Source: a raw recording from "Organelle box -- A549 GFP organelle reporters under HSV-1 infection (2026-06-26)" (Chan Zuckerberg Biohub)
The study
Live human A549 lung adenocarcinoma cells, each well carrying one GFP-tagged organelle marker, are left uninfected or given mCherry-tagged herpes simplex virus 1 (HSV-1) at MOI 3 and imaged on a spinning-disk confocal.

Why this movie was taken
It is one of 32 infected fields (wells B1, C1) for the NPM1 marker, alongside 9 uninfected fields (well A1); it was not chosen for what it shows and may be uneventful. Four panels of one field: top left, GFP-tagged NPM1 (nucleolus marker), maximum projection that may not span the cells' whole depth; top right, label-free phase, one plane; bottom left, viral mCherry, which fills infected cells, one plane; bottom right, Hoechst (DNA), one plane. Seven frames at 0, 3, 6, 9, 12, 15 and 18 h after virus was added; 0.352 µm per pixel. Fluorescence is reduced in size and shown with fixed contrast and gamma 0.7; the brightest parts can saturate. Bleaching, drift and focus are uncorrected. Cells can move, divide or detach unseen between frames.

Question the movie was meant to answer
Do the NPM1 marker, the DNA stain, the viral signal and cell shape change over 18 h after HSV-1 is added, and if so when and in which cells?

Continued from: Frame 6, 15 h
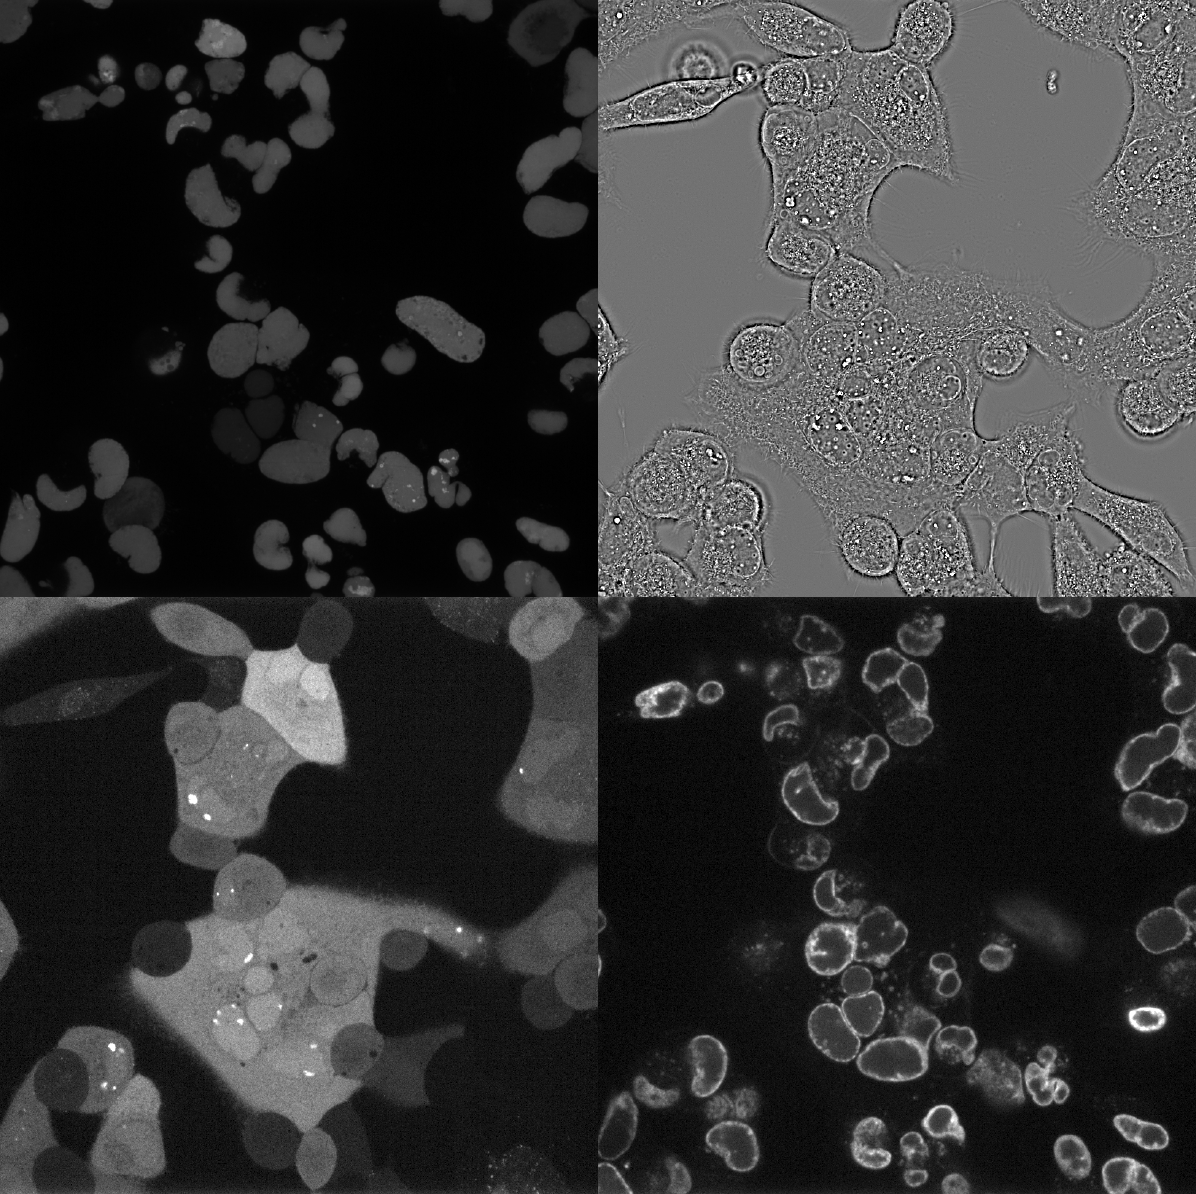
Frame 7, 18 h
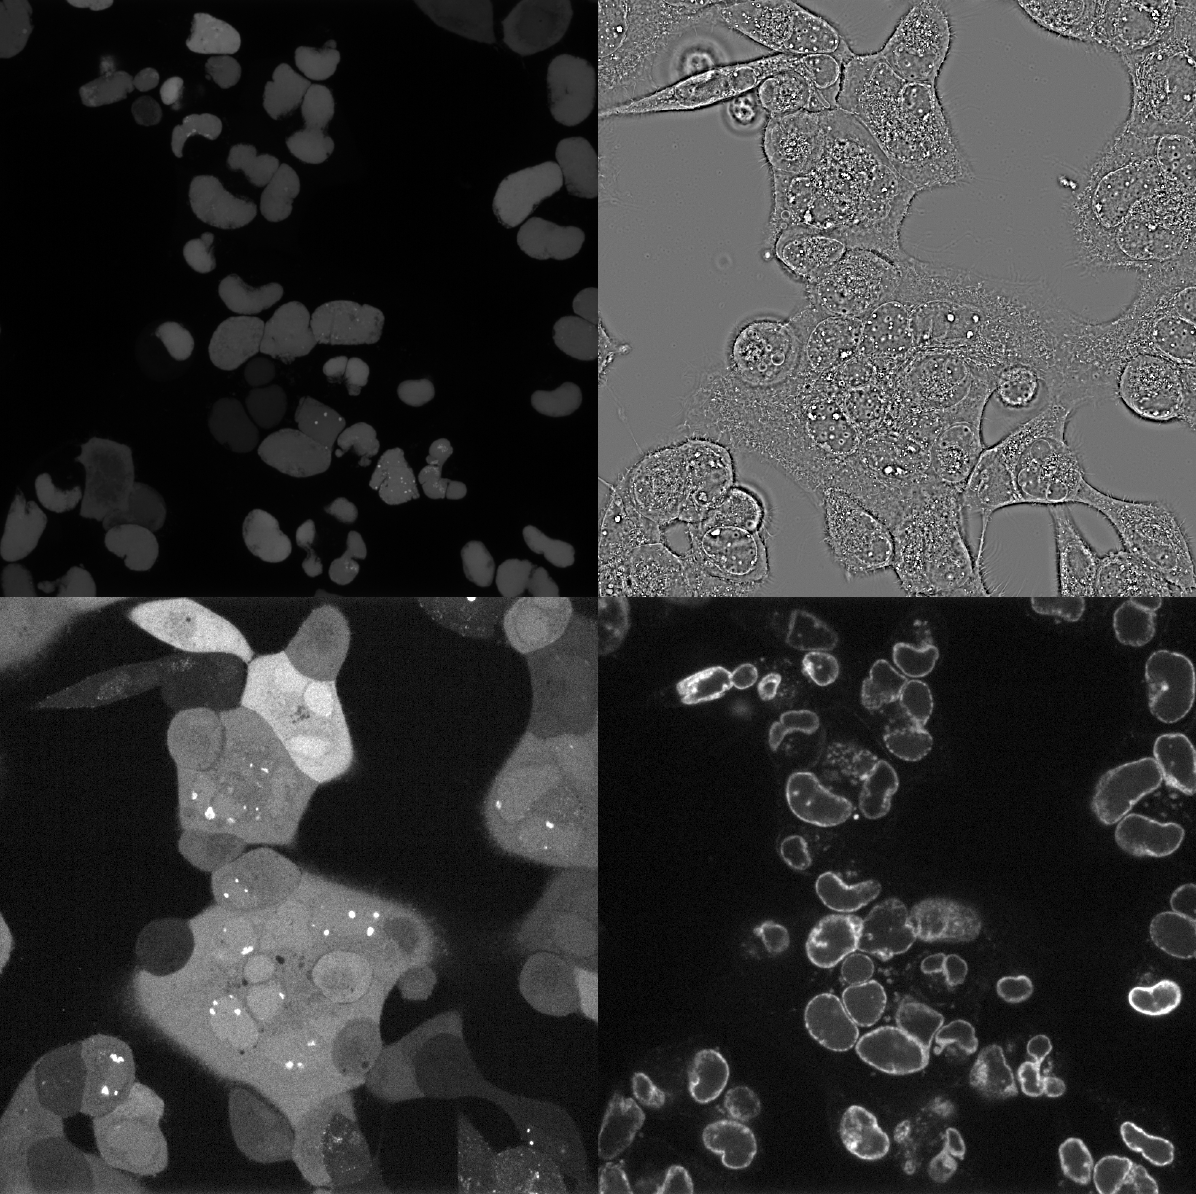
Nuclear retention of NPM1 is failing in more cells. Two further cells, the puncta-bearing one at lower left and one at the upper edge, had nuclear NPM1 at 15 h and now hold it throughout the cell, making four with the two seen earlier. Hoechst still outlines their nuclei, and NPM1 can look lower over the nucleus than around it, so simple mixing through a leak may not be the whole cause. Nuclear pore damage with envelope impairment is known late in HSV-1 infection (PMC6584977); loss of import or retention is also possible. Elsewhere NPM1 stays diffuse and nuclear, with specks in a few nuclei.

Viral expression is still catching up in late cells but has levelled off in early ones. The tapered cell and the rounded cell beside the brightest neighbour gain much mCherry, while the multinucleate area and bean-nucleus cell barely change. The multinucleate area's outlying elongated nucleus moves in beside its upper, NPM1-bright nuclei as the arm holding it retracts, consistent with nuclei gathering in one shared cytoplasm. mCherry puncta lie over it and other nuclei, so some may be intranuclear.

The small bright-Hoechst nucleus at right is larger again and intact. Uninfected fields remain spread with clear nucleoli at 18 h, so these changes are not simply imaging stress.

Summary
Nucleoli are liquid-like sites of ribosome assembly, and NPM1 marks their granular layer. HSV-1 replicates in the nucleus and, in other studies, displaces host chromatin (PMC6832731) and disperses NPM1, partly through the viral protein UL24 (PMC3019417). At 0 h the cells were spread, with bright NPM1 bodies in most nuclei and no detectable mCherry. By 3 h some nucleoli were loosening, and one multinucleate cell had very faint mCherry and Hoechst rims. By 6 h that mCherry-positive area had more than tripled and held extra nuclei, probably through fusion; retraction had opened gaps. From 9 to 12 h mCherry rose and spread while NPM1 bodies shrank to specks. By 15 h NPM1 was nearly uniform in most nuclei, many were hollow and indented, and in two infected cells NPM1 had left the nucleus to fill the cell; by 18 h it had in four. Early cells had by then levelled off in mCherry while later ones still gained it. Timing differed between cells, probably because infection began at different times. Expanding replication compartments probably displaced the DNA, but viral DNA was not labelled. Widespread lysis was not evident.

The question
All four readouts change. Viral mCherry is barely detectable in one cell at 3 h, clear in several by 6 h, and reaches most cells, at very different levels, by 15–18 h. NPM1 begins loosening by 3 h; nuclei with distinct bodies fall from nearly all to about half at 9 h and about one in seven at 15 h. Some cells disperse NPM1 before detectable mCherry, others well after. Hoechst rims start in the first mCherry-positive cell by 3 h and mark about a third of nuclei at 6 h and three quarters at 15 h. Retraction is clear by 6 h, including in mCherry-negative cells, and mostly complete by 9 h. Three uninfected fields, all from one well, show none of this: bodies persist, cells stay spread and some divide. Two other infected fields, one from a second well, repeat the sequence. This supports infection as the cause, but three-hour gaps limit tracking, and NPM1 also dims somewhat per nucleus without virus, so its full loss here cannot be read as protein loss.

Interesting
1. Nuclei in the multinucleate area share even mCherry, yet the original cell's paired nuclei and micronucleus stay dimmer in NPM1 than their neighbours through 18 h. Fusion probably joined cells with different NPM1 levels, with little NPM1 exchanged between nuclei. The difference is clear and fusion likely, though unseen. Mixing differently labelled cells would test fusion; photobleaching one nucleus would test exchange.

2. Bright mCherry puncta multiply from 12 h; roughly three quarters overlie nuclei and most coincide with dense phase bodies. They could be intranuclear viral protein assemblies, aggregates or overlying vesicles. I am confident of the overlap, not of its identity. Confocal stacks with capsid and lamin staining, then electron microscopy, would distinguish these.

3. Four infected cells lose nuclear NPM1 between 12 and 18 h, although Hoechst still outlines their nuclei; similar cells occur in the second infected well. Pore or envelope damage is possible, but NPM1 sometimes looks lower over the nucleus than around it, suggesting failed import or retention as well. The redistribution is clear, the cause open. An inert nuclear reporter and lamin imaging every few minutes would separate them.

